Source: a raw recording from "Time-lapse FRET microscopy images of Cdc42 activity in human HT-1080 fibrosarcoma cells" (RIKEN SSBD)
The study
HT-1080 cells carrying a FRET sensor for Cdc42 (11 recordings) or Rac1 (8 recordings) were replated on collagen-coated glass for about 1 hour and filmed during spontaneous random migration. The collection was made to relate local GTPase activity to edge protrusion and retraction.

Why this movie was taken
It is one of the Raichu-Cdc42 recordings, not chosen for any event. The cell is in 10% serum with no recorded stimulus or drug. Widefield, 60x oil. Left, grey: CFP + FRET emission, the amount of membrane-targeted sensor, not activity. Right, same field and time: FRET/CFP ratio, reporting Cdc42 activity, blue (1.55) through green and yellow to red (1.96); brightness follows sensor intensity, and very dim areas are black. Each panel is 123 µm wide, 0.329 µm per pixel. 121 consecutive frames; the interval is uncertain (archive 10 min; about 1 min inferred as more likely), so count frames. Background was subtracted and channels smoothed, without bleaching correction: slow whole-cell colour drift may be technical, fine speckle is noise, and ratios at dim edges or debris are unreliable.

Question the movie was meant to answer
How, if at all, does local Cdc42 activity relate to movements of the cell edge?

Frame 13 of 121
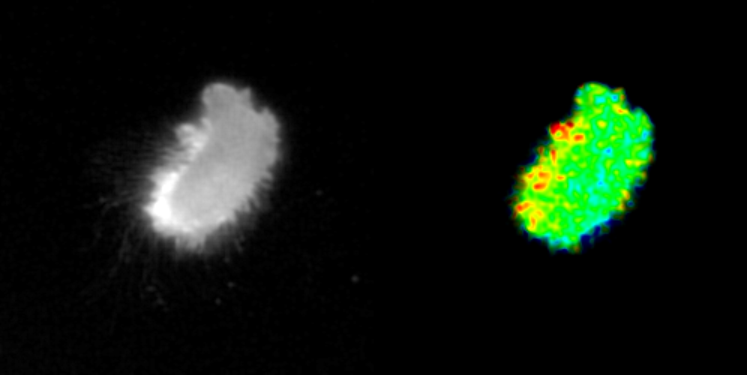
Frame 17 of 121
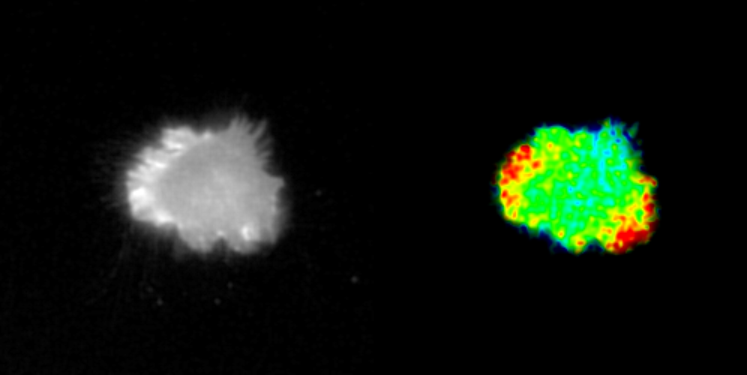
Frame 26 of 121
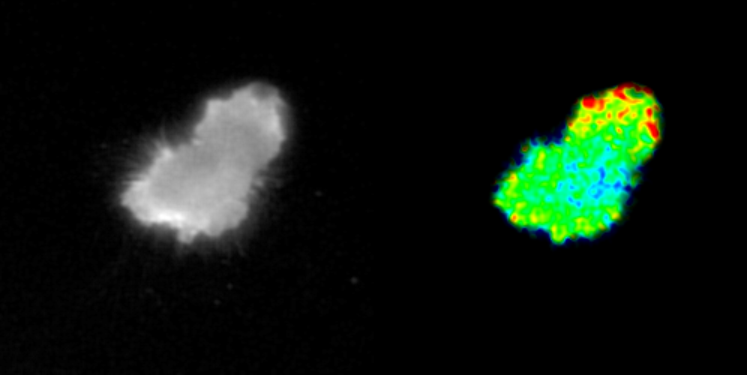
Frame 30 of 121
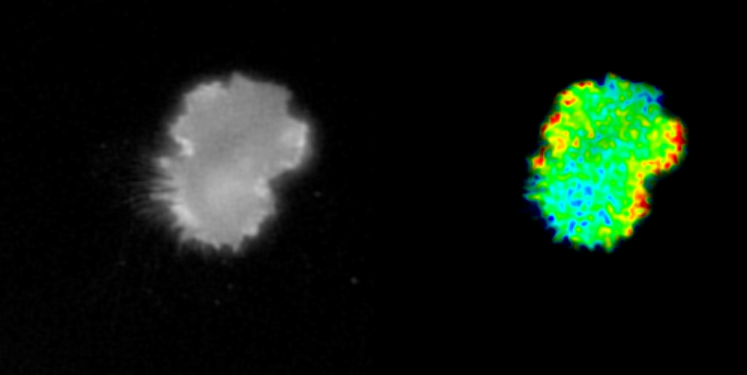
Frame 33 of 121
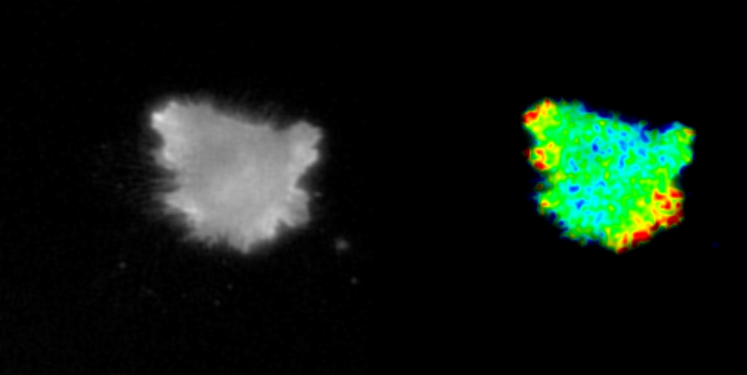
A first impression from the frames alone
Fronts stall first, lose active Cdc42 second, and retract last after a variable pause. Seen: several fronts stop advancing while still active, then quiet while almost fully extended, then withdraw. The quiet pause ranges from about one frame (53-54) to about three (71-74), and near frames 113-116 an edge is rescued instead. Inference: loss of Cdc42 activity is unlikely to cause the stall. Tension, Rac1 or actin supply may end the advance, while adhesion strength and RhoA-driven contraction set when the edge lets go. The quiet extended state may be a decision point between rescue and collapse.

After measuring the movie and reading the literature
Edge stalls before Cdc42 fades, then retracts
In 60 of 62 scored protrusions of one crawling tumour cell, the edge slowed before its active Cdc42 had half faded and pulled back fastest afterwards, an order that the already published lag of Cdc42 behind edge movement largely produces by itself; a separate quiet waiting stage was rare in this cell.

What could not be tested comes first: only Cdc42 was imaged, without perturbation, so no cause is shown for the stall or for letting go.

The first reader saw fronts stop while Cdc42 was still active, then fade, then withdraw. That order is real in the four cells scored. In cell01, 60 of 62 protrusions slowed, then lost half their ratio, then retracted fastest, against 43% on average when ratio traces were shifted in time. Cells 03, 10 and 09 gave 43 of 45, 34 of 37 and 26 of 30. In cell01 about 82% of the ratio amplitude remained at the edge maximum. The first step is weaker elsewhere: half loss followed the edge maximum in 73% of events in cell09 and only 57% in cell10.

The order is mostly not new. Edge velocity leads the ratio by about one frame, and any lagged copy of velocity is still high when the edge stops and falls through its midpoint before retraction is fastest. A linear velocity filter trained only on the other three cells, with noise added, gave the order in 78-91% of events, against 87-97% observed. The observed values sit at or above its upper limit in three cells, so the lag is the main but perhaps not the whole source. The source study reports this lag, protrusion and retraction preceding activation and inactivation, in its 11 Cdc42 cells, by 30-60 s in its discussion. Another opened study describes stalled fibroblast edges with Rac1 and Cdc42 still active.

The quiet extended stage is the weak part. In cell01 half loss to 20% retraction takes a median 0.6 frame, and two or more quiet, extended frames occur in 1 of 62 events. Fibre-stripped masks lengthen the interval to 0.9 frame, slightly above prediction. The right lobe at 71-74 is a genuine slow case but was already creeping back, and the edge that re-advances near 113-116 never went quiet. Pauses exceed the lag prediction in cells 09 and 10. With retraction fibres stripped from the mask the excess vanishes in cell09 and remains in cell10, where 31 of 38 events exceed one frame against 41-71% predicted. One cell, poorly fitted by the filter, is a lead only.

The inference that Cdc42 loss does not cause the stall is only partly supported: activity mostly persists at the stall in cells 01 and 03, but is already declining, and the source authors argue that edges follow the rate of change of activity. The decision point is not supported: ratio adds little to edge history in forecasting the next three frames.

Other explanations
1. A distinct quiet, extended decision state before rescue or collapse. For: cell10 pauses >1 frame in 31 of 37 (84% versus 36-65%), with fibre-stripped masks 31 of 38 (82% versus 41-71%), and >=2 quiet-extended frames in 18 of 38 (47% versus 13-37%). Cell09: 21 of 30 (70% versus 31-62%), but the excess is gone with fibre-stripped masks (16 of 26, 62% versus 32-66%). Cell03 shows none (36% versus 31-58%); cell01 only a marginal one with fibre-stripped masks (all). Against: ratio adds little to edge history in forecasting 3-frame displacement (CV R2 0.532 to 0.556, 0.156 to 0.157, 0.386 to 0.407, and 0.579 to 0.643 in cell03); in stalled extended sectors ratio correlates weakly with the next move (rho 0.07-0.33, sectors overlap, n inflated; cell09's 0.33 falls to 0.11 with a stricter edge). About 10%.
2. Loss of Cdc42 activity causes the stall. Against: about 80% of amplitude remains at the edge maximum in cells 01 and 03; but only 58-64% in cells 10 and 09, and the ratio already falls 1-2 frames before the maximum. The source paper argues that edges respond to the derivative of activity. Not excluded, about 25%; compatible with the best explanation.
3. Artefact: sequential FRET/CFP exposure or dim edges. A moving-edge error should follow velocity without lag and vanish at stall; the signal persists and appears 2-5 um inside. Raw channels were not available, so this is indirect. About 5%.
4. Tension, actin supply, adhesion, Rac1 or RhoA setting each stage: cannot be tested, only Cdc42 was imaged.

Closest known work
PMC4669460, opened: nearest; matched study, same cells and sensor, same lag of Cdc42 behind edge movement. Differs: correlation and regression, not events. Left as new: the event-by-event numbers and cell10's longer pauses.
PMC4766498, opened by passages: REF52 fibroblasts with PDGF or Y-27632 pulses; Rac1/Cdc42 activity remains during stalling, with RhoA proposed to stall the edge. Differs: Cdc42 stays active in retraction, and edge-proximal Rac1 is lost.
PMC8942371, opened by passages: key-event alignment of Rac1 and RhoA, with optogenetics; Rac1 nadir at fastest protrusion, peak at fastest retraction; Cdc42 not analysed.
PMC10724141, opened by passages: A431 cells; Rac active in protrusion with minimal delay, Rho later; no Cdc42 edge timing in the passages read.
PMC10297213, opened by passages: model and MDA-MB-231 data; velocity peak precedes Rac1/Cdc42 peak, explained by derivative control.
PMC7380942, PMC10881163, PMC11378911: search result openings only.

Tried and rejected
Order as evidence for separate stages: rejected, a linear velocity filter largely gives it, also when fitted on other cells. Longer pauses as a shared property of cells 09 and 10: rejected for cell09, where fibre-stripped masks remove the excess. Ratio as predictor of rescue versus collapse: little gain. Rescue at 113-116 from a quiet state: ratio stays above the cell median, and a whole-cell flicker occurs at 114.
Could processing make it? Temporal smoothing: no, order is 91% without it in cell01. Band averaging and channel smoothing (0.64 um) blur space, not time. Fixed-angle sectors mix neighbouring edge as lobes slide sideways, not excluded. Widefield thickness largely cancels in a ratio (established knowledge). Fastest retraction follows stall by construction. First-crossing scoring in noise is covered by the noise-added null.
Could not be run: raw-channel exposure test, ROCK inhibition, paxillin, RhoA or Rac1 imaging, real time units.

